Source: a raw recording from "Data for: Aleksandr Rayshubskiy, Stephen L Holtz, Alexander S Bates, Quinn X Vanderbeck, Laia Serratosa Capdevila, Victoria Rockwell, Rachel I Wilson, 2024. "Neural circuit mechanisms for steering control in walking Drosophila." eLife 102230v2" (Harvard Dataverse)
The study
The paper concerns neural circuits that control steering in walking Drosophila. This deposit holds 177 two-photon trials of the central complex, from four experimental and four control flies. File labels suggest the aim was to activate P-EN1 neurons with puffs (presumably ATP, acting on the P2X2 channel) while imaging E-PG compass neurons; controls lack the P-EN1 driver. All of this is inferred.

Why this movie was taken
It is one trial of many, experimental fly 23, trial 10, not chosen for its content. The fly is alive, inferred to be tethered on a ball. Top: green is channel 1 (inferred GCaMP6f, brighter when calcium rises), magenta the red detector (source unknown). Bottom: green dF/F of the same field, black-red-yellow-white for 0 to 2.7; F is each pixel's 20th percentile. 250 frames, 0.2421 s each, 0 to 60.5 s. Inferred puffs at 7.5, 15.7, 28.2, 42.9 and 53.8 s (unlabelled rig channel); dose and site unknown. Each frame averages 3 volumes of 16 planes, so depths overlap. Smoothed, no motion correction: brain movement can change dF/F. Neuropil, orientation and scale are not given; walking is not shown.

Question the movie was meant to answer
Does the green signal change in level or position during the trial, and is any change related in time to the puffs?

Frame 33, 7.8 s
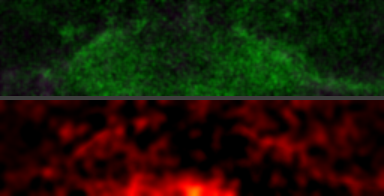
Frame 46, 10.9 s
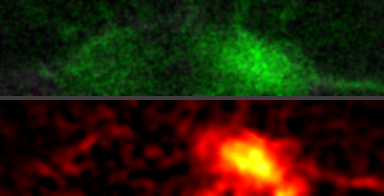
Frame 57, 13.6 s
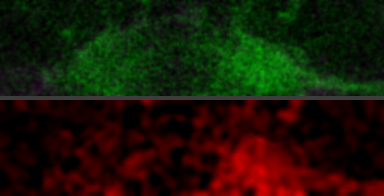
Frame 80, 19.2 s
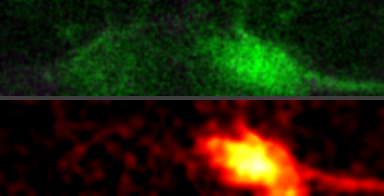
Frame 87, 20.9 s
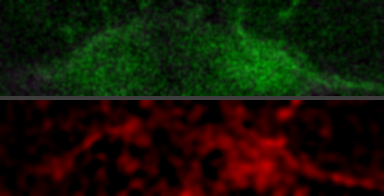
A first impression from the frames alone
A puff-linked calcium patch appears at about the same site whatever the E-PG bump was doing beforehand. Seen: a lower-border patch follows all five inferred puffs (about 7.8, 16.5, 28.7, 43.5 and 54.4 s). The usual lobe was already silent before two puffs and active or declining before three, and before the fourth its focus had slid toward the midline. Known: P-EN to E-PG connections are offset, so a pure shift should leave the new position dependent on the old one. Inference: a roughly fixed landing site looks more like a local reset or seeding of the bump near the puff pipette than a rotation by a set offset. A bump hidden below the field could still have been shifted.

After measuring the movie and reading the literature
Puffs send the compass bump to one spot
After each of five puffs meant to excite turn-signalling neurons, the fly's compass activity appeared at about the same spot at the edge of the view, a tendency the authors' own Methods already report and used to choose when to puff.

Not testable here: whether the puff resets the compass or rotates it by a set amount. That needs the whole ring, and these movies are cropped at the lower edge.

E-PG neurons carry a bump of activity round the ellipsoid body that stands for heading. ATP puffs in these flies were meant to excite P-EN1 neurons, which shift that bump when the fly turns. The first reader saw a bright patch at the lower border after each puff, at about the same place.

That is there. The patch rises after 5 of 5 puffs, p=0.004 against all circular shifts, with or without the third puff, which is followed by brain movement. It starts within about half a second. The right lobe was active before three puffs and silent before two. Landing centroids are x 175-199, against about x 255 for the active lobe. One measurement goes the other way: change over the whole field is not puff-locked in this trial (p=0.14), because the lobe also comes and goes by itself.

In-plane movement does not explain it: 25 non-puff frames with larger shifts have no patch. Each frame averages 16 planes and 3 volumes, so depth movement and mixing of depths cannot be excluded, and the field edge and dim midline make the site look more exact than it is. Averaging would not create a patch timed to puffs.

It repeats with exceptions. In fly 23 trial 22, 3 of 4 puff episodes give a patch, two at the same place and one about 40 px away. Fly 19 responds to 2 of 2 puffs and fly 17 to 1 of 1. The two fly 19 landings average x 228 and 176, so they do not support a single site; the bump did move in opposite directions from opposite starts, which is only a hint. One no-puff trial is quiet but has no clear bump; one driver-less control shows no significant locking (p=0.09-0.18), though two of its ten puffs precede large changes.

In this movie the bump was in the same lobe in all three trials where it could be seen beforehand, so a fixed rotation predicts the same landing. A site set by the pipette is my preferred reading, about 70%, resting mainly on the authors' statement.

The source paper's Methods say that the bump tended to jump to the same location in every trial of an experiment, and that puffs were timed by hand to use this. That also means starting positions were chosen. Jumps needing the driver, and returns, are reported too. Figures could not be viewed. What remains is the phase plot and the question of seeding from no bump. The observation is sound, ordinary for this experiment and already stated by its authors.

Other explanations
1) Fixed-offset rotation: fits the three visible-start puffs equally well; not excluded; about 20%. 2) Brain movement bringing brighter tissue or another depth into view: non-puff shifts give no patch (25 frames) and the no-puff and control movies show no locking, but z-movement was not measurable; about 5% as the main cause, and it probably contributes to puff 3 and to fly23 t22 at 25 s. 3) ATP or pressure acting without the driver: one control movie only, p=0.09-0.18, weak evidence from me; the paper's four control flies (Fig 4B caption) speak against it; about 4%. 4) Spontaneous bump movement: fixed-patch p=0.004, but whole-field p=0.14; about 1% as the explanation of all five. 5) Selection: the authors timed puffs by hand to maximise jumps, so starting positions are chosen, which weakens any reset inference. 6) Sameness exaggerated by the field edge and the dim midline: true for precision, not for the presence of the patch.

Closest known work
Nearest opened: PMC12279373 (source paper): same flies and manipulation, and it states the same-location landing. What is left as new: only whether a puff can act from no visible bump, and the explicit reset-versus-offset test; neither is settled here. Green et al. 2019, cited there for the ATP/P2X2 method and earlier bump jumps: searched for, not found, not opened, so known to me only through the source. PMC5440168 ('Angular velocity integration in a fly heading circuit', abstract only, not opened): P-EN turn signals and their connections to compass neurons. PMC10881393 (opened, keyword passages): rotates the visual bar and stimulates FC2 goal neurons; no P-EN puffing in the passages seen.

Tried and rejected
Brain motion as main cause (two landmark regions, non-puff motion frames, shifted static image, known-shift check): rejected for in-plane motion, untested for depth. Chance timing: rejected for the fixed patch (p=0.004), not for whole-field change (p=0.14). dF/F peak column as landing site: rejected as inflated. My earlier claim that fly19 converges on one spot, and so speaks strongly for reset: withdrawn after averaging (228 against 176). My earlier p for fly23 t22 counted the 6.2/6.4 s pair twice; counted once it is 0.008 (4 episodes), and 0.042 for the 6.2 and 16.7 s puffs alone. Landing against starting phase: not possible with a cropped ring. fly02 and fly19 t11 not opened (limit of 5 reached).

